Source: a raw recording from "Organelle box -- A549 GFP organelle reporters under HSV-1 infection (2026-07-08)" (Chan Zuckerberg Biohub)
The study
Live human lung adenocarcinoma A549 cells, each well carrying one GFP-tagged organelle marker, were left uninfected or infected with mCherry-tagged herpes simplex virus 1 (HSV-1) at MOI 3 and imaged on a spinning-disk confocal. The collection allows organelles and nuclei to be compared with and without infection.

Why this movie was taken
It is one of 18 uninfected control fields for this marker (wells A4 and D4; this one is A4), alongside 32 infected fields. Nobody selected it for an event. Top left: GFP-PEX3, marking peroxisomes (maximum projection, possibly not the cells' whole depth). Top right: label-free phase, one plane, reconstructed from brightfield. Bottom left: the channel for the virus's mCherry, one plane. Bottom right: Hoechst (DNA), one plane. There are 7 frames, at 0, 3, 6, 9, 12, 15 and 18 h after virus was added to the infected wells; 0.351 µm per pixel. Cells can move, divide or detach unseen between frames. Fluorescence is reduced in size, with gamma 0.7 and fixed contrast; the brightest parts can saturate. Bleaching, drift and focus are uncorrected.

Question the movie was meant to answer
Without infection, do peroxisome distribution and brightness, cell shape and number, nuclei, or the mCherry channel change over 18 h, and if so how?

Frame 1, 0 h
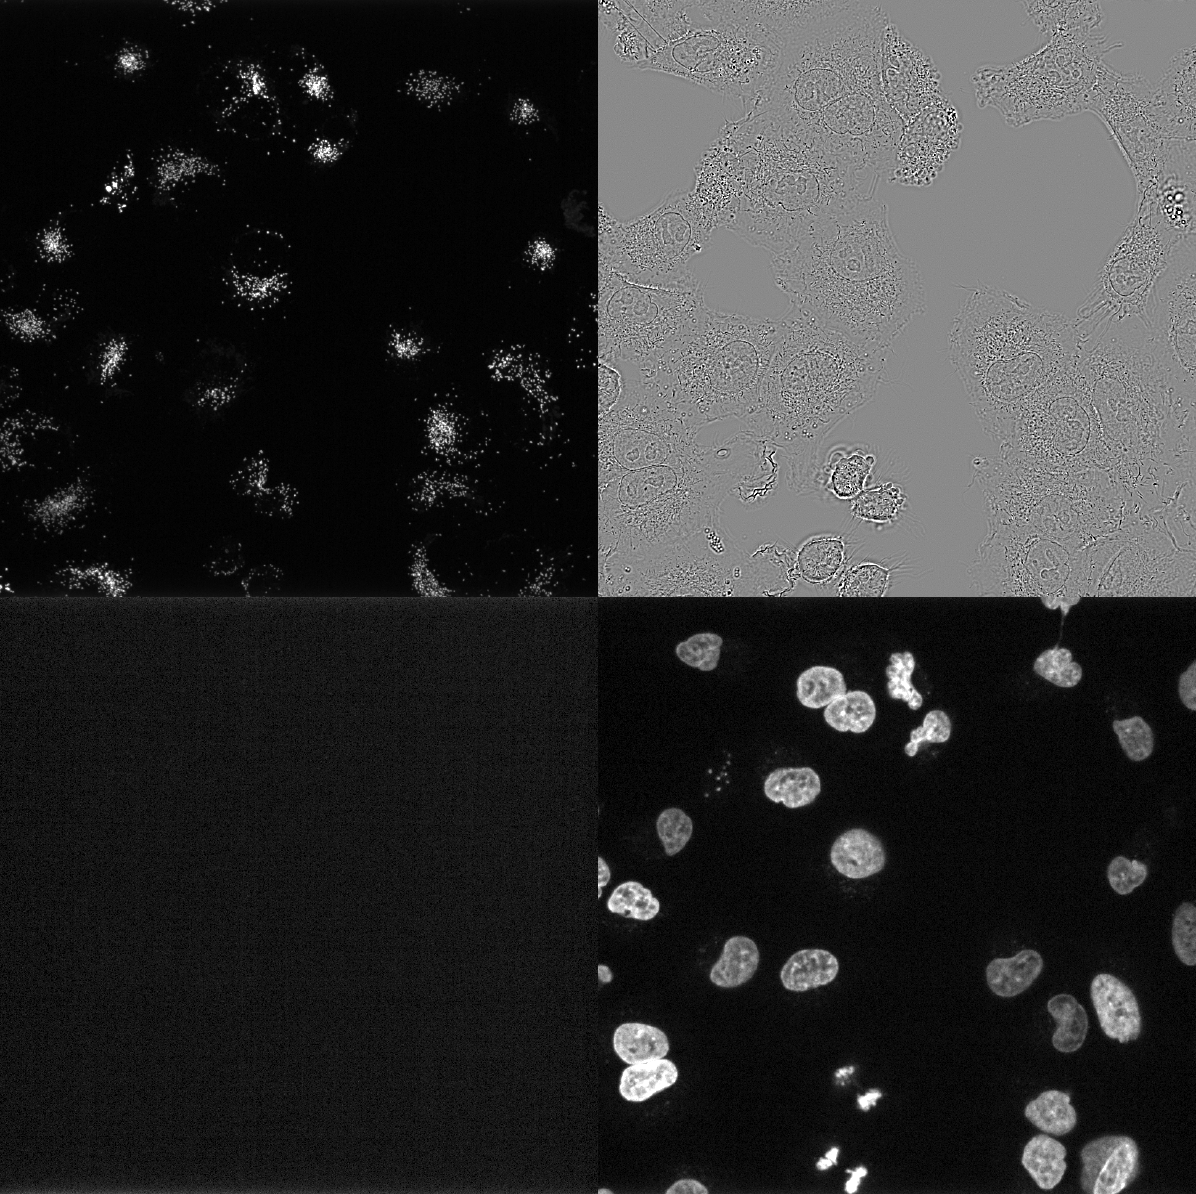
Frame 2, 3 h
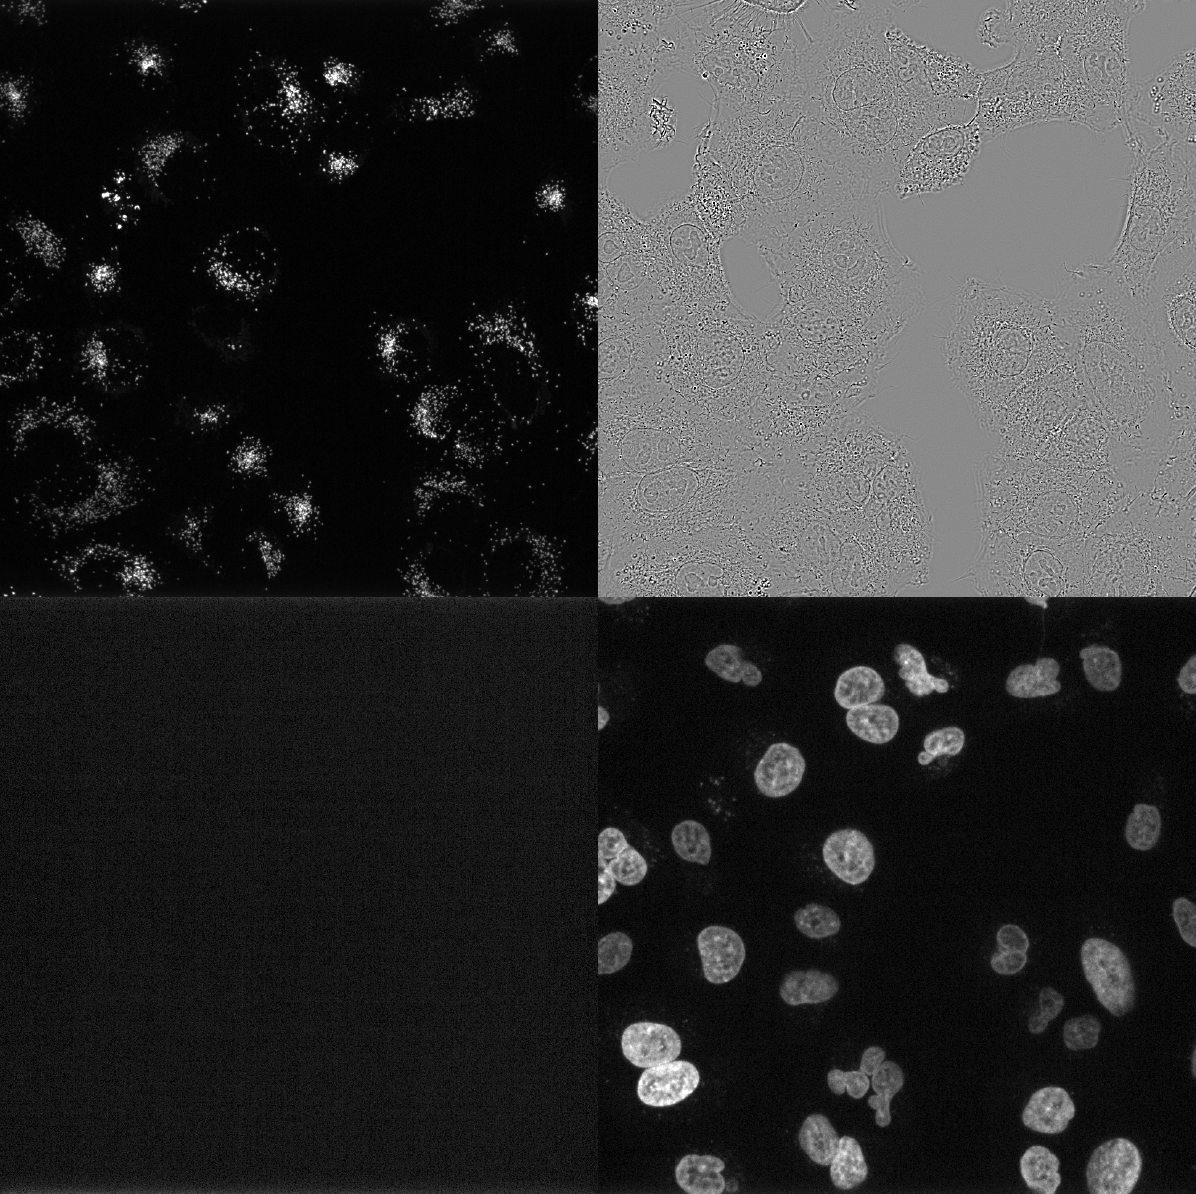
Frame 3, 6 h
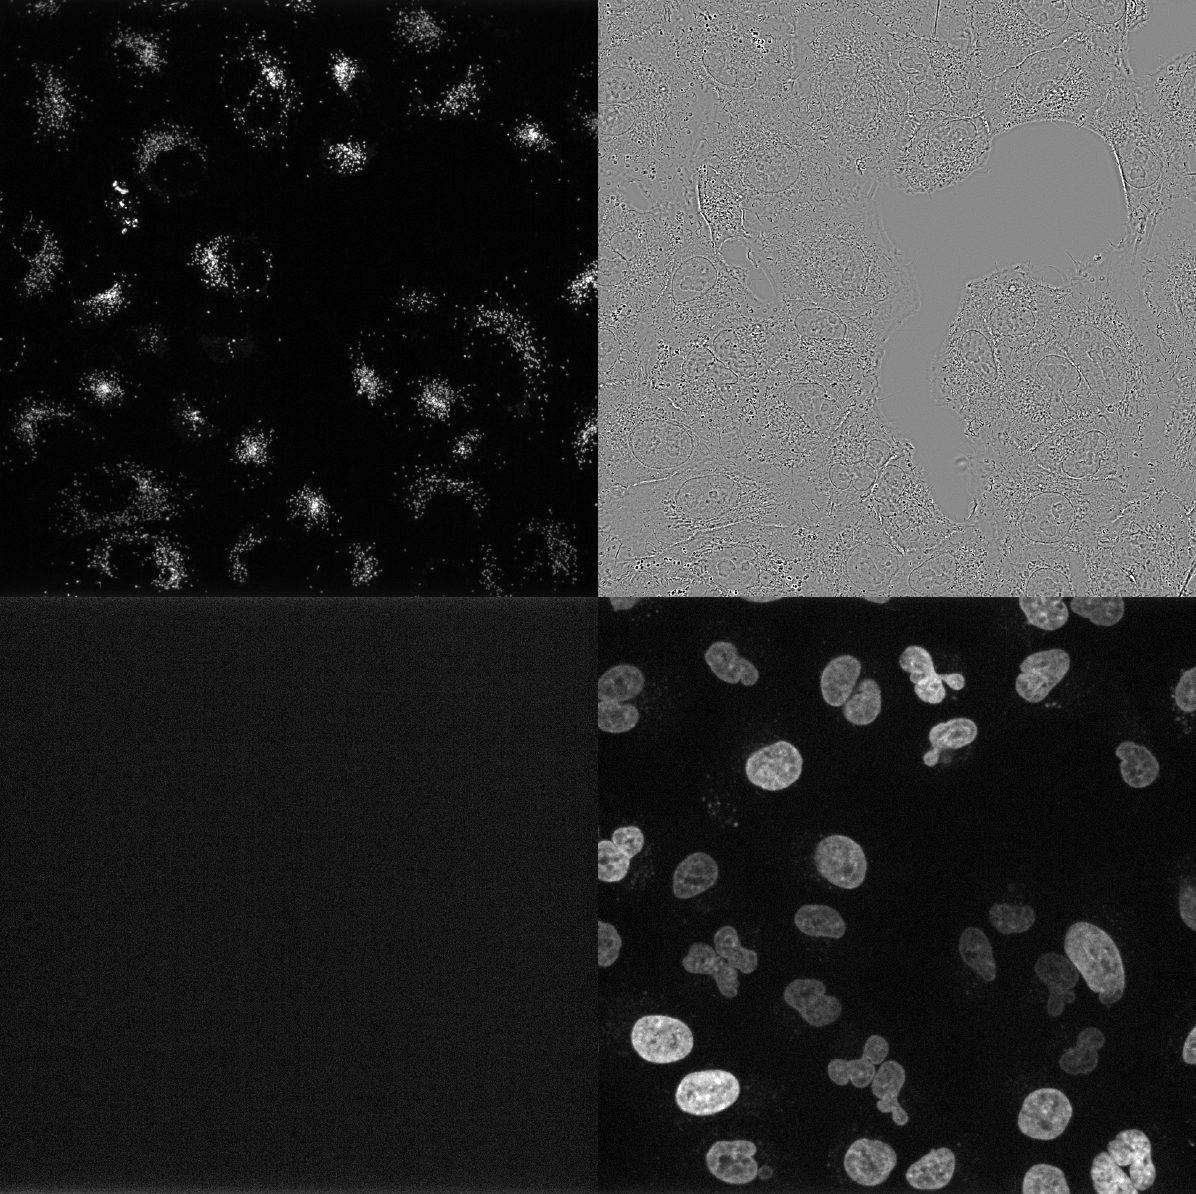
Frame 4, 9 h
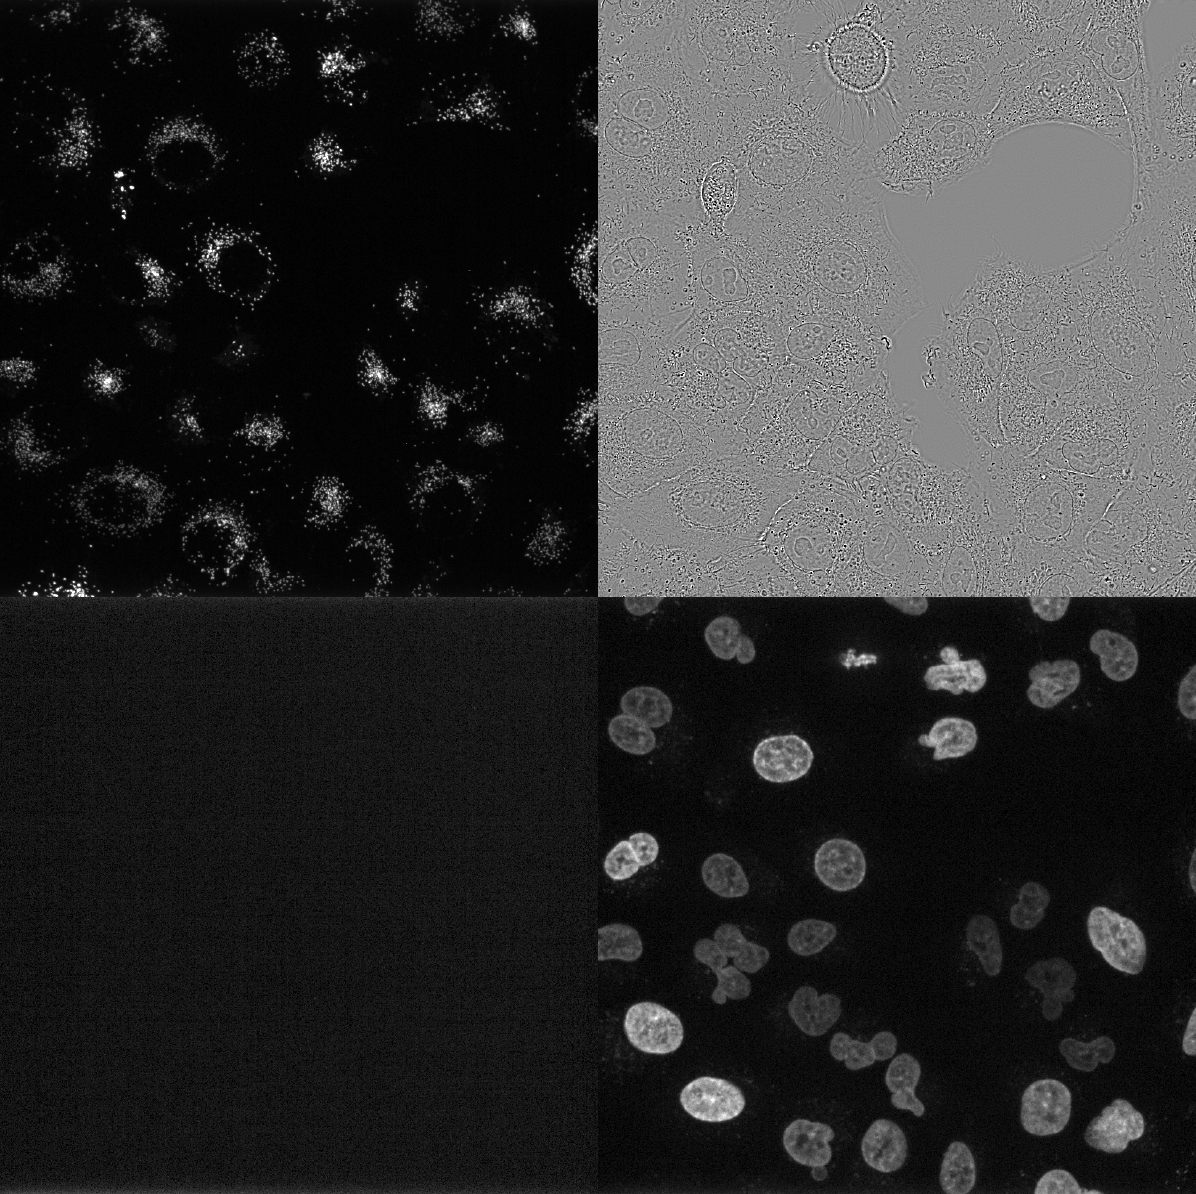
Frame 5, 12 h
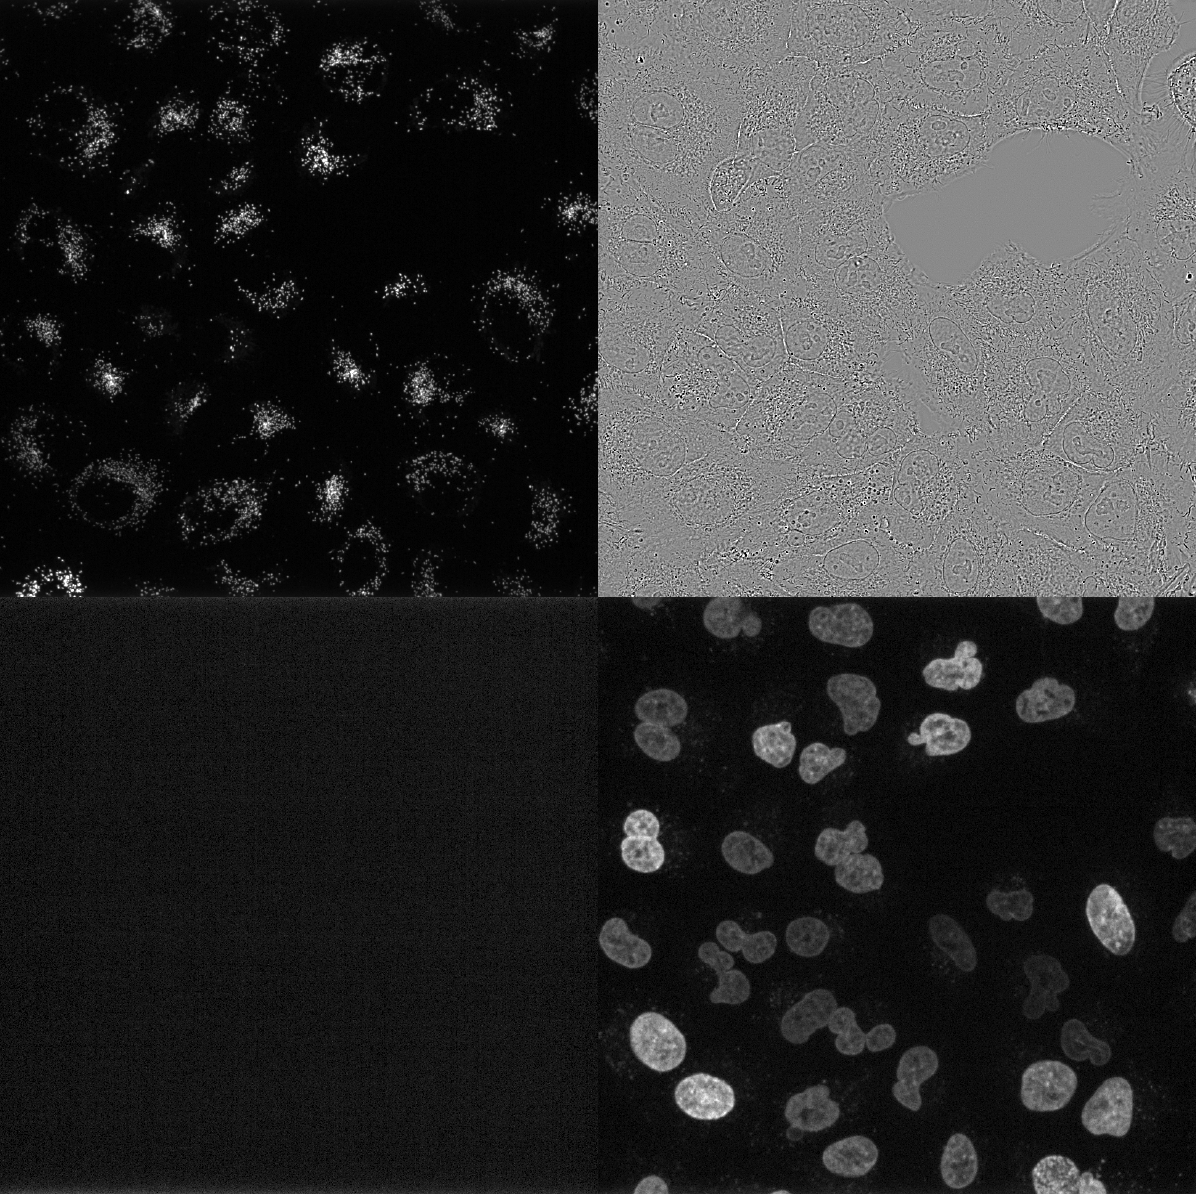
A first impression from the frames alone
Large, bright nuclei wait about 9 to 15 h before dividing, which is long for ordinary G2. Seen: these five nuclei already look large, and several look bright, at 0 h. They are still intact at 9 h (two at upper centre), 12 h (right oval and one lower-left) or 15 h (the other lower-left), and are then replaced by smaller nuclei. Established: G2 usually lasts only a few hours in cultured human cells. Inference: the earlier reading that large size marks G2 may be incomplete. These cells may be delayed in G2 by DNA damage, Hoechst or light, or they may be near-tetraploid cells passing through S phase. The wait would link cell-cycle delay to the many lobed nuclei that appear after division.

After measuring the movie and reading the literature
Long wait before division is probably ordinary
Five nuclei in uninfected lung cancer cells do stay whole for 9 to 15 hours before dividing, but nothing in the film shows that they were stalled just before division, and a wait of that length is expected for about a third of ordinary dividing cells.

The cell-cycle phase of these nuclei cannot be read from this movie, and the test I relied on to show that they were still growing came out against me. What is solid is the timing: 5 of 5 named nuclei are whole at 9 h (D, E), 12 h (B, C) or 15 h (A) and are replaced in the next frame by smaller nuclei (A's daughters judged by eye).

The description "large and bright at 0 h" is only partly right. Two of 5 are clearly large (C and E, percentiles 95 and 89); A, B and D are at 53, 74 and 68. Two of 5 are clearly bright.

All five later exceed their 0 h area, but none grew more than other round nuclei in the field (ratios 0.77-0.99), and only D rises over 5% after 3 h. Across 14 dividers in three control fields, 13 enlarge but only 3 exceed their field by 5%. The field includes young nuclei and few matched cells, so this does not show a stall either. Integrated Hoechst never rises in the five, but it falls field-wide and varies 4- to 7-fold between cells, so it cannot place a cell in S or G2.

Two facts still favour an ordinary cycle. Size at 0 h does not mark G2: 4 of 6 daughters followed in the movie reach 220 µm² or more without dividing. And the wait is of expected length. Nuclei counts in 4 of 4 control fields imply rough doubling in 24-29 h, for which about a third of cells should be 9-18 h from division (calculated). Published S plus G2 in other human lines is 11-14 h (the nearest paper). The first reader's puzzle arises only if the cells were already in G2 at 0 h, which was assumed.

Could the data handling produce this? Hoechst is a single plane, not a projection, reduced in size with gamma 0.7 and fixed contrast. These can distort area and brightness, and the field-wide early area rise may be partly such an effect; they do not create the divisions. Sampling every 3 h limits timing, and mothers and daughters are matched by position. The tracks elsewhere were hand-picked: 7 of 8 in D4_1 and 1 of 1 in D4_3 waited at least 9 h, which is not a rate.

Cause is untested. There is no phase reporter, unstained control, dose or ploidy measure. A G2 delay from dye or light is a known effect of related dyes and remains possible, about 15%. The link to lobed daughters was not counted. Nothing new is established; ordinary cycling is the best guess, about 70%.

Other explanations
1. G2 lengthened by Hoechst or light. About 15% as the main cause. For: no growth in excess of the field in 5 of 5; no rise over 5% after 3 h in 4 of 5 (A, B, C, E); no Hoechst rise in 5 of 5; Hoechst-type dyes can delay G2. Against: mitoses continue, counts rise in 4 of 4 control fields, and a size plateau is not specific to G2. Untested: no phase reporter, dose, or unstained control.
2. Near-tetraploid cells in S phase. About 5%. For: C and E are large at 0 h (2 of 5). Against: the tracked dividers in three fields end at 287 ± 32 µm², so these are not unusual among dividers. Ploidy not measurable here.
3. Measurement effects shape the apparent growth or plateau. About 10% as the main reason the phase cannot be read. Area rises field-wide (medians 1.14 and 1.17 over the first two intervals here); edge sharpness is steady at 0.29-0.32, which excludes only gross defocus. It does not affect the timing.
4. Waiting causes lobed daughters. Untested and uncounted. Lobed nuclei also follow anaphases already present at 0 h.

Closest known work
Nearest: PMC6423720 (opened in part): S 7.6-10.1 h and G2 3.4-4.0 h, G2 variable, in RPE, U2OS and H9. It explains a 9-15 h wait without delay; differs in cell line, reporter and no Hoechst. Nothing established here is new beyond it.
PMC8242012 (opened in part): nuclear area rises up to about two-fold over the cycle in FUCCI2 MDA cells, median cycle 30 h. Our field-normalised areas do not independently show this.
PMC5962532 (opened in part): SiR-Hoechst delays or arrests G2 in RPE1 and U2OS; closest to the first reader's mechanism, different dye.
PMC11468280 (opened in part): Hoechst 33342 reduces proliferation from about 57 nM; no tracked G2.
PMC6123973 (opened in part): integrated Hoechst as DNA content needs dye saturation and no pixel saturation, not established here.
PMC10509460 (opened in part): SiR-DNA with light gives anaphase bridges; bears only on lobed daughters.

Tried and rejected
"Still growing at 0 h, hence not G2": withdrawn as a demonstrated claim, because growth did not exceed the field in 5 of 5 here and exceeded it by 5% in only 3 of 14 overall. Smooth growth-then-plateau curve: also weakened, because its groups differ in size; with the first two frames dropped, relative area is flat (1.00, 1.01, 1.04, 0.98 at 0, -3, -6, -9 h), while the fixed cohort of nine still goes 245, 270, 305, 307, 295 from -12 h to 0. Integrated Hoechst as DNA content and brightness as a G2 mark: rejected. A and B as sisters: birth not filmed. A4_1: 0 h out of focus. D4_3 nucleus Y: flat at 210-224 µm² for 9 h before a possible metaphase; this would favour a plateau, but the link is uncertain, so it was left out of the aligned curves. Nucleus n2 in this field enlarges 199 to 309 µm² without dividing by 18 h, so large size alone does not predict prompt division. No A549 phase lengths found; searches used up.

